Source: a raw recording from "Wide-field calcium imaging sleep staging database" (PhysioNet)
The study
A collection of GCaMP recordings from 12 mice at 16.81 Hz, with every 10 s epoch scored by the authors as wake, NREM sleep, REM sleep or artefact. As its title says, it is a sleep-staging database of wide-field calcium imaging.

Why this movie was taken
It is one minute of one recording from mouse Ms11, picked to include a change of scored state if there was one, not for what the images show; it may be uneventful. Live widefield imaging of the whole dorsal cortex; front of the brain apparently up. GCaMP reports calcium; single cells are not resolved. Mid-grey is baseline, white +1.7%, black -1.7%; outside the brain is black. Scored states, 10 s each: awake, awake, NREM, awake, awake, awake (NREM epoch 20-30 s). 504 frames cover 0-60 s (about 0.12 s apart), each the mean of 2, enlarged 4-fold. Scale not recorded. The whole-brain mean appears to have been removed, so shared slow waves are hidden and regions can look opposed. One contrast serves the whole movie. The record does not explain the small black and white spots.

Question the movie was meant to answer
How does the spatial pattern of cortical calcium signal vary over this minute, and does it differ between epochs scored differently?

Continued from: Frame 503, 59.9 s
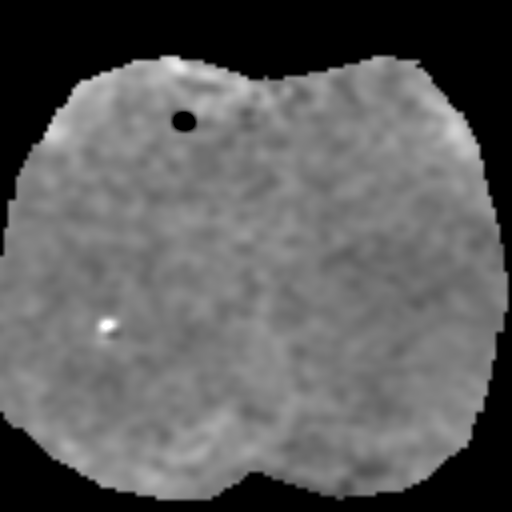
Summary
The mouse's dorsal cortex combines thalamic input, local circuits and callosal fibres. GCaMP reports the pooled calcium of many neurons, mixed with blood absorption and brain motion. Most cortex stayed within about 0.4% of the brain-wide mean. Until about 32 s, parietal and visual areas swung slowly and bilaterally: low at 2–3, 9.5, 13–14.5 and 27.5–30.5 s, usually with frontal or sensorimotor cortex relatively higher, and high near 7.7 and 31.6 s. Paired paramedian areas, probably limb and trunk sensorimotor cortex, rose near 11.5 and 14 s, jumped at 33.8 s, and stayed raised from about 36.5 to 46 s. From about 35 to 52 s the unspotted hemisphere's lateral somatosensory cortex sat above the mean and the opposite lateral cortex slightly below. Shared or unequal thalamic drive could explain this, but so could blood volume or brain position.

The fastest changes lay along the posterior and anterolateral margins, over probable venous sinuses and vessel edges: brief at 0–0.6, 3.8, 10.3 and 11.2–11.7 s, stronger or longer at 33.6–36, 46–48, 51.2–54.5 and 57.4 s. Reversals within 0.1–0.2 s favour brain motion or venous change over firing. The midline rose from about 0.7% below the mean to near it at 33.6–34.3 s and never returned. By 59.9 s most of the cortex was close to even again.

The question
The movie answers this partly. Regional signal varied weakly over seconds, between near-evenness (0.0, 21.5 s) and posterior dips (2.4, 13.8, 28 s), and these occurred in both scored states, so neither separates them. Strong margin events appeared only in wake-scored time, which could reflect movement, but they are probably not mainly neural; weaker ones fell inside NREM at 20.3–20.7 and 28.4 s. The midline step and the lasting hemispheric difference began 3.5–5 s after NREM scoring ended. Wake-scored time before 20 s resembled NREM more than it resembled wake-scored time after 34 s, so the change does not follow the scoring. Another recording of this mouse, scored awake throughout, shows a similar midline step with posterior margin events. Within 20–30 s no slow wave crossed the cortex, and fast regional fluctuation was no larger than in scored wakefulness; a steady 1 Hz travelling pattern of about 0.1% would have stood out, but a wave shared by all areas would be removed with the mean. Slow waves can also occur in resting wakefulness (PMC5401891). With one NREM epoch, no wake–NREM difference in cortical activity is established.

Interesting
1. The midline, probably the sagittal sinus, was darkest near 26 s with fine side branches like draining veins, stepped up at 34 s, peaked at 53 s and ended near the mean. In other mice, cortical blood volume is larger in NREM sleep than in wakefulness (PMC7758068), so sinus blood may fall with arousal, yet the midline was nearly as dark in earlier scored wakefulness. Confidence that this is vascular or motion: moderate; that it tracks arousal: low. Haemoglobin-sensitive reflectance, pupil and body-movement recordings would test it.

2. The sensorimotor rise after 34 s outlasted the margin events by many seconds and extended laterally only in the unspotted hemisphere. It could reflect limb movement or posture driving the hemispheres unequally, or a changed brain position. Confidence in a neural cause: low to moderate. Limb video with haemodynamic correction, and callosal or thalamic silencing, would separate the sources.

3. The dark spot moved forward by about 1.5% of the brain's length from 0 to about 43 s and then held, whereas the bright spot barely moved but gained a dark flank. A simple drift should carry both equally, and both lie at the same places in other recordings of this mouse, so they probably belong to the preparation. Confidence in slow drift: low, since both are saturated. Registering raw frames to vessels and imaging a calcium-insensitive fluorophore would test it.

